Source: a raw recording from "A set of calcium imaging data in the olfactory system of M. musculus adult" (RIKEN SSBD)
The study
In vivo two-photon GCaMP imaging of sensory neurons, their axon terminals in glomeruli, and mitral/tufted (M/T) cells, comparing activity during nasal airflow and during odors at several dilutions.

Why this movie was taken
It is one recording of many in an odor series, not chosen for what it shows. A tracheotomized living mouse receives artificial sniffs, one per 0.6 s (inferred), and 'Hex' (hexanoic acid or hexanal, 1:100, read from the file label) for 12 s. GCaMP3 reports calcium in M/T cells, inferred to be dendrites in glomeruli. Both panels show the same 429 x 24 µm strip, 0.66 µm per pixel. Top: gray fluorescence, lightly smoothed. Bottom: dF/F against the 48-53 s mean, 4 µm blur: black no change, red +30%, yellow +80%, white +150% or more, blue -25%, cyan -50%. The 264 frames, each the mean of 3 scans, are 0.106 s apart, covering 48.0-75.8 s of an 81 s recording. Odor onset, about 55 s, is inferred from signals in sampled trials of the series; no stimulus or breathing trace exists. Motion, bleaching and detector offset are uncorrected. No structure is labelled.

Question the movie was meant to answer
Does fluorescence in this strip change around the odor period, and if so where, when and in which direction?

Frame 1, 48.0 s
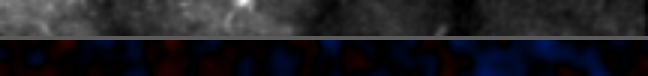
The strip crosses the surface of a living mouse's olfactory bulb, where mitral and tufted (M/T) cells probably spread their dendritic tufts inside glomeruli. In each glomerulus, the axons of sensory neurons that share one odorant receptor release glutamate onto these tufts, while periglomerular and other local interneurons inhibit both the axon terminals and the M/T cells. Depolarization and spiking let calcium into the dendrites, and GCaMP3 brightens, smoothing the electrical activity over hundreds of milliseconds. Airflow alone can drive this circuit, since many sensory neurons also respond to mechanical stimulation, so the artificial sniffs may keep it rhythmically active before any odor arrives. The experiment asks whether Hex adds excitation to that background, suppresses it, or does neither.

The M/T cells are now in their pre-odor state. Resting GCaMP3 fluorescence forms broad hazy patches separated by darker gaps, consistent with dendritic neuropil divided by glomerular borders or blood vessels; a small bright spot beside a curved process may be a soma or a thick dendrite. Calcium differs only weakly from baseline, in scattered patches of both signs. The slight deficit in the dim neuropil at one end could be sniff phase, but low photon counts would look similar. No glomerulus-sized response stands out.

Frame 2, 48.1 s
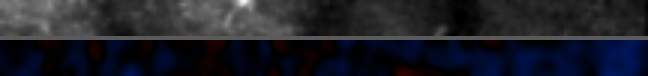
The M/T cells remain in their pre-odor state, and no glomerulus switches on or off in this tenth of a second, about one sixth of a sniff cycle. Most of the dim neuropil now sits slightly below its baseline, and the deepest deficit has moved to its far end, which was near baseline one frame ago. The drop averages about 7% at the extreme edge, 3% in the outer dim neuropil and 1-2% elsewhere. A real drop would mean that dendrites there are clearing calcium between sniff-driven inputs, but GCaMP3 typically takes hundreds of milliseconds to dim, so the edge step is steeper than clearance or inhibition should give. Photon noise could make the smallest changes, but not readily 7% averaged over a whole patch. A slight movement of the brain, perhaps tied to the sniff, is more likely at the edge.

In the brighter neuropil, the weak patches of both signs have rearranged without holding to any dendritic territory, while the bright spot and curved process keep their place and shape. Only recurrence at the 0.6 s sniff interval could show whether the deficit belongs to the airflow cycle.

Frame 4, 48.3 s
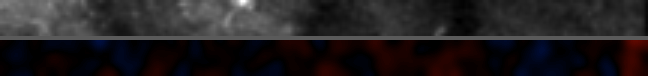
The M/T cells show no odor-like response, but the dim half of the strip has swung from slightly below its baseline to near or weakly above it in about 0.2 s. The recovery is uneven: the neuropil nearer the strip's middle rises first, while the deficit toward the far end lasts one frame longer and partly persists, before the extreme edge turns positive.

A sniff could do this: airflow-driven glutamate release would depolarize the tufts, and GCaMP3 brightens faster than it dims. However, the rise runs across the dark gap that probably marks a vessel or glomerular border, and the brighter neuropil barely shares it. A small detector-offset shift or brain movement would also weigh most on dim tissue. Independent photon noise is an unlikely cause, because it should not give such broad areas the same sign. Recurrence every 0.6 s within dendritic territories would favour sniff-driven calcium.

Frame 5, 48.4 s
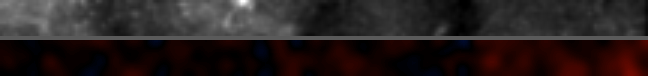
The M/T dendrites in the far, dim neuropil have moved from slightly below baseline to weakly above it, by roughly 10% over most of this area and more at the extreme edge. The rise now fills nearly the whole stretch beyond the dark gap, while tissue at and just before the gap, positive a frame ago, falls back toward baseline. This weakens my earlier point that the rise ignores the gap, since the signal now roughly respects that probable border.

An airflow-driven volley of glutamate onto one glomerulus's tufts could produce this, and GCaMP3 can brighten within a frame or two. The drop beside the gap, however, is too quick for calcium clearance and is probably noise or movement. The brighter neuropil also leans faintly positive, so a shift in focus or detector offset, proportionally largest in dim tissue, remains possible. Persistence for several frames, then recurrence near 0.6 s, would favour a sniff response.

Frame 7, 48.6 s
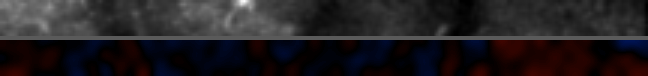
The M/T dendrites beyond the dark gap stay weakly above baseline for about 0.2 s, then start to fade, while the rest of the strip slips from faintly positive to near or slightly below baseline. Because the two sides of the gap now differ in sign, a uniform detector-offset shift, which I raised earlier, explains this less well. A local process fits better: probably a small airflow-driven calcium rise in one glomerulus's tufts, though brain movement or a focus shift affecting that tissue remains possible.

Near the gap the signal still holds, but one corner of the far end drops below baseline within a single frame, too fast for calcium clearance and GCaMP3 decay, so that part is probably noise or movement. The low near 48.1 s, rise, and fading now could fit one 0.6 s sniff, but less than a full cycle has been seen. Another low near 48.7 s followed by a rise would support it.

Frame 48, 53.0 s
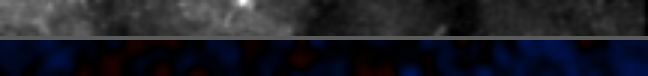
The M/T dendrites are still in their pre-odor state after 5 s of artificial sniffs, but they are not silent to the airflow cycle: the weak rise and fall keeps returning about every 0.60 s. It is small, roughly 2-3% from trough to peak in the brighter and mid-strip neuropil, 4-6% beyond the dark gap and about 10% at the extreme edge, yet it is several times larger than fluctuations at other rates. The mid-strip neuropil leads the neuropil beyond the gap by nearly 0.1 s, which a uniform detector-offset shift would not produce.

This fits weak, mechanically driven glutamate input to many glomeruli at once; in other work, airflow drove sensory axons in about half of all glomeruli, to different degrees [PMC13116878]. The earlier rise beyond the gap was therefore one cycle of a strip-wide rhythm, not one glomerulus answering alone. Sniff-locked focus movement or changes in blood volume could still contribute, especially at the edge. The current slight deficit is part of this cycle, not inhibition. No territory shows a sustained calcium rise or suppression, and the bright spot and curved process hold their place, so Hex must produce something larger and longer-lasting to count as a response.

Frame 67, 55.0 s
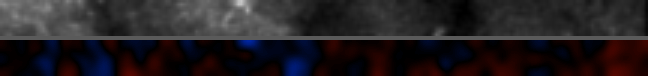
The M/T dendrites enter the estimated time of odor onset without a clear Hex response: no glomerulus-sized territory shows a sustained calcium rise or fall. What has changed since 53.0 s is probably the position of the tissue. Small deficits now stay put for at least 0.7 s along the edge of the brighter neuropil, at the bright spot and on one side of the short process near the far gap, with weak gains on that process's other side and at the gap's far border. Such pairing fits a brain shift of a micron or two, possibly with some focus change, rather than synaptic inhibition.

The dim far neuropil rises weakly around 54.4-54.6 s, dips by 54.8 s and rises again by 55.0 s, starting at its extreme end. That timing is compatible with the 0.6 s sniffs driving weak glutamate input, but breathing-linked movement could do the same. The latest rise is no larger than earlier flicker, so it cannot yet be credited to Hex.

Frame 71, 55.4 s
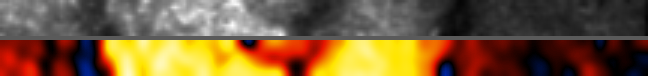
The M/T dendrites in two neighbouring territories, roughly 120 and 80 µm wide, now respond strongly, probably to Hex. Calcium climbs abruptly between 55.2 and 55.3 s to about 30-60% above baseline, then to roughly 80-120% by 55.4 s. Both rise within the same frame, probably as odor-activated sensory axons release glutamate onto two glomeruli's tufts in a single sniff. Fine dendritic texture brightens, while the dark strip between the territories rises less. The neuropil beyond the far gap stays near baseline and the opposite end gains only weakly, so the excitation is glomerulus-selective, with no clear suppression.

At 55.1-55.2 s the tissue slides sideways by some 15 µm, producing paired gains and deficits at borders and the bright spot, then partly returns. This is more than the micron or two I suggested earlier, but sliding alone cannot brighten two whole territories. The residual deficits beside the spot and short process are probably displacement, not inhibition.

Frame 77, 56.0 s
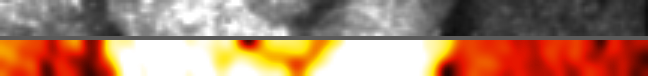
The two strongly excited M/T territories climb past 100% above baseline by 55.5-55.6 s, but their time courses then diverge. The larger one eases to about 105% on average by 55.8 s and climbs again to about 150% by 56.0 s. This second rise begins about 0.6 s after the first, as expected if the next sniff delivers a fresh volley of odor-driven glutamate before GCaMP3 has decayed. The smaller territory climbs higher, to about 190-200%, and holds there through the larger one's dip. Its tufts may receive longer-lasting input, or its calcium signal may be near a ceiling that hides the sniff cycle.

The rest of the strip also joins during this first sniff. The end opposite the dim neuropil gains about 35% by 55.6-55.7 s and then dips with the larger territory. The dim neuropil beyond the far gap starts at about 55.4 s, only a frame after the strong territories, but climbs slowly, through about 12% at 55.5 s to 30% by 55.8-55.9 s, and holds. I called the excitation glomerulus-selective too soon: selectivity now lies in strength and speed. The slow climb could reflect weaker receptor input or indirect excitation within the bulb. Light from out-of-focus active dendrites may contribute, but spillover from the neighbours should have matched their faster rise. No territory shows suppression.

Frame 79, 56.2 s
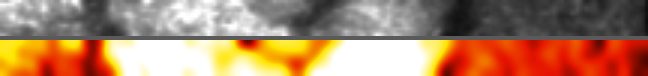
The M/T dendrites at the end of the strip opposite the dim neuropil respond more strongly to the second odor-laden sniff than to the first. Calcium there averages about 35% above baseline at 56.0 s and 53% by 56.2 s, with brighter patches near 80%, mostly through one 0.1 s step; the first sniff had taken it to about 36%. Borders and the dark spot between the strong territories hold still, so sliding tissue does not explain this. The rise is patchy, and the dark strip separating this end from the larger territory holds some of the lowest values nearby, which argues against simple light spread from that neighbour.

The step follows the larger territory's second rise by about one frame, so the same sniff probably drives both. The growth from sniff to sniff could come from odor concentration in the nose or dendritic calcium building up; receptors less sensitive to Hex, or excitation through bulb circuits, could explain the lower level. The larger territory has just passed its peak of about 155% and begins to ease, while the smaller one drifts only slightly below 200%. The dim far neuropil edges up to about 35% without a matching step. No suppression appears.

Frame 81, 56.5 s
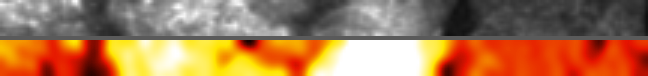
The M/T dendrites in the larger strong territory are relaxing between sniffs: calcium falls from about 140% above baseline on average at 56.2 s to about 100% by 56.5 s, in steps over about 0.2 s. Borders stay put, so this is not sliding. It resembles the dip near 55.8 s, about one sniff earlier, which strengthens the reading of a sniff-locked glutamate volley followed by calcium clearance. The pace suits GCaMP3 decay, so active inhibition is not needed, though periglomerular cells may help end each burst.

The end opposite the dim neuropil fades in parallel by a smaller amount, supporting a shared sniff drive. The smaller strong territory barely takes part, easing only from about 193% to 181%. Its input may last longer through the cycle, or its calcium signal may be near a ceiling. The dim far neuropil creeps up to about 40% and looks more uniform, without the others' fade. That fits slower, poorly sniff-locked excitation, although an out-of-focus contribution remains possible.

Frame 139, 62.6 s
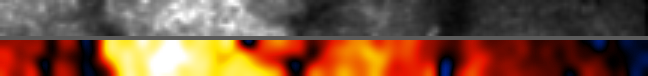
After about 7 s of probable Hex exposure, the M/T territories have adapted unequally. The larger strong territory still averages about 110% over baseline, with a core above 150%, and its sniff peaks have slipped only from about 155% to 125%. The smaller one has fallen from about 200% to sniff peaks near 65-70%; most of that loss came within about 4 s, and it has held since roughly 60 s. I suggested that the smaller one's tufts receive longer-lasting input, but across repeated sniffs its response fades more. Both still pulse together, peaking near 62.2 s, falling until 62.5 s and turning upward at 62.6 s, as expected for 0.6 s sniffs. Input therefore still reaches both, probably weakened in the smaller glomerulus by adaptation of its receptor neurons, which explained similar fading in other work [PMC4585128]; presynaptic inhibition or transmitter depletion could add to it.

The end opposite the dim neuropil pulses in step at a lower level. The dim far neuropil has dropped to about 5-20% without a strong pulse, so its excitation was not steady. Its extreme edge holds slightly below baseline; this could be mild inhibition, but displacement, focus drift or bleaching is as likely. Small deficits at borders and the spot still suggest displacement.

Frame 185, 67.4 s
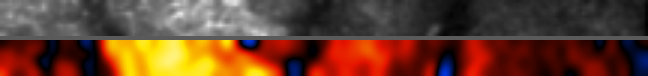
The M/T dendrites seem to have settled into a reduced, sniff-locked response, with little further adaptation over most of this interval. At 66.8 s, about seven sniffs after 62.6 s, calcium in both strong territories closely matches its earlier level, so the early fade has probably levelled off. Airflow still delivers odor-driven glutamate. The core of the smaller territory jumps to about 80-90% above baseline at 66.9 s, then falls to about 25-45% by 67.4 s, so its calcium still rises and falls freely with each sniff and is not held at a ceiling.

The larger territory is already near its peak when the smaller one jumps, and turns upward again at 67.4 s while the smaller still falls. Across the preceding sniffs the smaller one lags by only about 0.05 s, which could mean slightly weaker or later receptor drive, so its failure to turn at 67.4 s is the more notable change. Both are lower at 67.4 s than at 66.8 s, about one sniff earlier; odor may be ending near the expected 67 s, but slight timing drift could also explain it.

The opposite end follows the fall, while the dim far neuropil stays weak, with slow swells up to about 30% that do not follow the sniffs. Its edge deficit persists without establishing inhibition.

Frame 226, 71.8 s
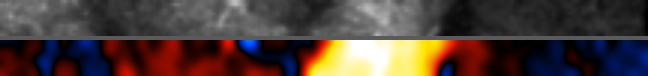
The two strongly responding M/T territories swap rank after the presumed end of odor near 67 s, and the smaller one first goes quiet. It misses the sniff due at about 67.5 s and sinks to about 12% by 67.9 s, then returns at 68.1-68.2 s with a pulse near 75%. Each of the next few sniffs drives it harder, to an average of about 145% at 70.0 s, and its core is still near 150% now. The larger territory gives one reduced pulse at 67.6 s, falls to about 35% by 68.1 s and is now near 10%. Borders hold, so this is not sliding tissue. While the smaller territory is silent, the dim far neuropil rises briefly to about 27% near 67.7 s, perhaps an answer to odor offset.

My earlier suggestion that the fade had levelled off now looks too simple, because the smaller glomerulus could still respond strongly. Pre-odor airflow never drove these tufts this hard. Probably residual, more dilute Hex now excites a sensitive receptor whose neurons had adapted or entered depolarization block at full strength; in other work, glomeruli that followed every inhalation at low concentration adapted strongly at higher ones [PMC8059884]. Relief from lateral or presynaptic inhibition is an alternative.

The opposite end is near baseline. The outer far neuropil and its edge sit slightly below, but bleaching or drift could explain that as well as inhibition.

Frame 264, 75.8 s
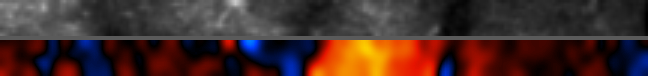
The smaller territory's M/T dendrites are winding down but still follow the sniffs, about 9 s after the presumed end of Hex. Their calcium jumps from about 50% above baseline on average at 75.2 s to about 95% at 75.4 s, then eases over 0.3 s to about 50%. A quick glutamate volley followed by slower calcium clearance and GCaMP3 decay fits this. The current frame sits in the trough; peak-to-peak the decline since 71.8 s is more modest, from about 130% to 95%.

The larger territory is near baseline but not silent. It still brightens by about 5-7% with each sniff, in step with the smaller one and more than the 2-3% it showed before odor, so a trace of Hex probably still reaches its receptors on top of airflow. The smaller one's slow decline also favours residual Hex clearing from a sensitive glomerulus; relief from its neighbour's inhibition is less likely, since that neighbour was already quiet at 71.8 s, though slow after-excitation remains possible.

The far dim neuropil nearer the gap has turned weakly positive, after a brief swell to about 14% near 72.7 s, so its earlier dip was probably not sustained inhibition or bleaching; the extreme edge stays about 10% low. Deficits at borders and the spot still look like displacement. Across the recording, Hex-linked changes are clearly excitatory, with no established suppression.

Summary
Odor-activated sensory axons release glutamate onto M/T dendritic tufts in glomeruli, and GCaMP3 reports the resulting calcium. From 48.0 to 55.0 s the strip shows only a small rhythm at the 0.6 s sniff interval, about 2-6% from trough to peak in most tissue and 10% at the far edge. Between 55.2 and 55.4 s, probably on the first Hex-laden sniff, two neighbouring territories rose together to about 90%; the larger then peaked near 155% at 56.1 s and the smaller near 200%. One end of the strip joined within the same sniff, reaching about 35% and then 53% at 56.2 s, and the dim far neuropil rose more slowly to about 40%. The kymograph, which samples the flank of the larger territory, shows pulses about 0.6 s apart until roughly 67.5 s, so odor input arrived in sniff-locked volleys. The larger territory's sniff peaks slipped only to about 115-125%, while the smaller's fell to about 70% within 4 s and then held. After the presumed odor end the larger fell to about 35% within a second. The smaller missed a sniff, sank to 12% at 67.9 s, then rebounded sniff by sniff to about 145% at 70.0 s; at 75.8 s it sat at about 50%, between pulses that still reached 95%.

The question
Yes: fluorescence rises strongly around the inferred odor period, mainly in two territories, and more weakly at one end and in the dim far neuropil. The 48.0 and 48.6 s frames show only the weak pre-odor rhythm; 55.4 and 62.6 s show the excitation; 71.8 and 75.8 s show it outlasting the presumed odor in the smaller territory. Suppression is not established: the tissue shifted by some 14 µm at 55.2 s and stayed about 4-6 µm from its starting place, so small deficits at borders, the bright spot and the far edge could reflect displacement or drift. The movie answers where, when and direction clearly for the strong territories, and only partly for the dim neuropil. Three repeat recordings of the same odor show the same order of events, so a stimulus-locked response is well supported; attribution to Hex remains probable, because no stimulus trace or blank trial is available here.

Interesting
1. The smaller territory faded during odor, went nearly silent for about half a second, then rebounded while the larger was quiet; all three repeats show the same. Its receptor may be sensitive, with neurons adapted or in depolarization block at full strength and released as residual Hex thins. Concentration-dependent adaptation of glutamate input is known from other glomeruli [PMC8059884]. The rebound is clear; the cause is uncertain. Imaging axon terminals across dilutions with a measured odor trace, then blocking inhibition, would separate receptor from circuit causes.

2. A weak 0.6 s rhythm was present before odor across the whole strip, and its timing relative to the later odor pulses is nearly the same in all four recordings. Airflow therefore probably drives these glomeruli weakly, with the smaller territory leading the far neuropil by nearly 0.1 s. Confidence is moderate for the cause, since sniff-locked focus movement or blood-volume changes could add to it. Stopping the airflow, or varying its rate in blank trials, would test this.

3. The dim far neuropil began within about 0.1 s of the strong territories but reached half its peak some 0.3 s later, lacked strong sniff pulses, and rose briefly to about 27% at 67.7 s, while the smaller territory was silent. This offset rise recurs in the three repeats. Weak receptor input, excitation within the bulb or out-of-focus light could explain the onset; only the last fits poorly with a rise when its nearest bright neighbour is dark. Confidence is low; imaging several depths and comparing axon terminals with M/T dendrites would help.

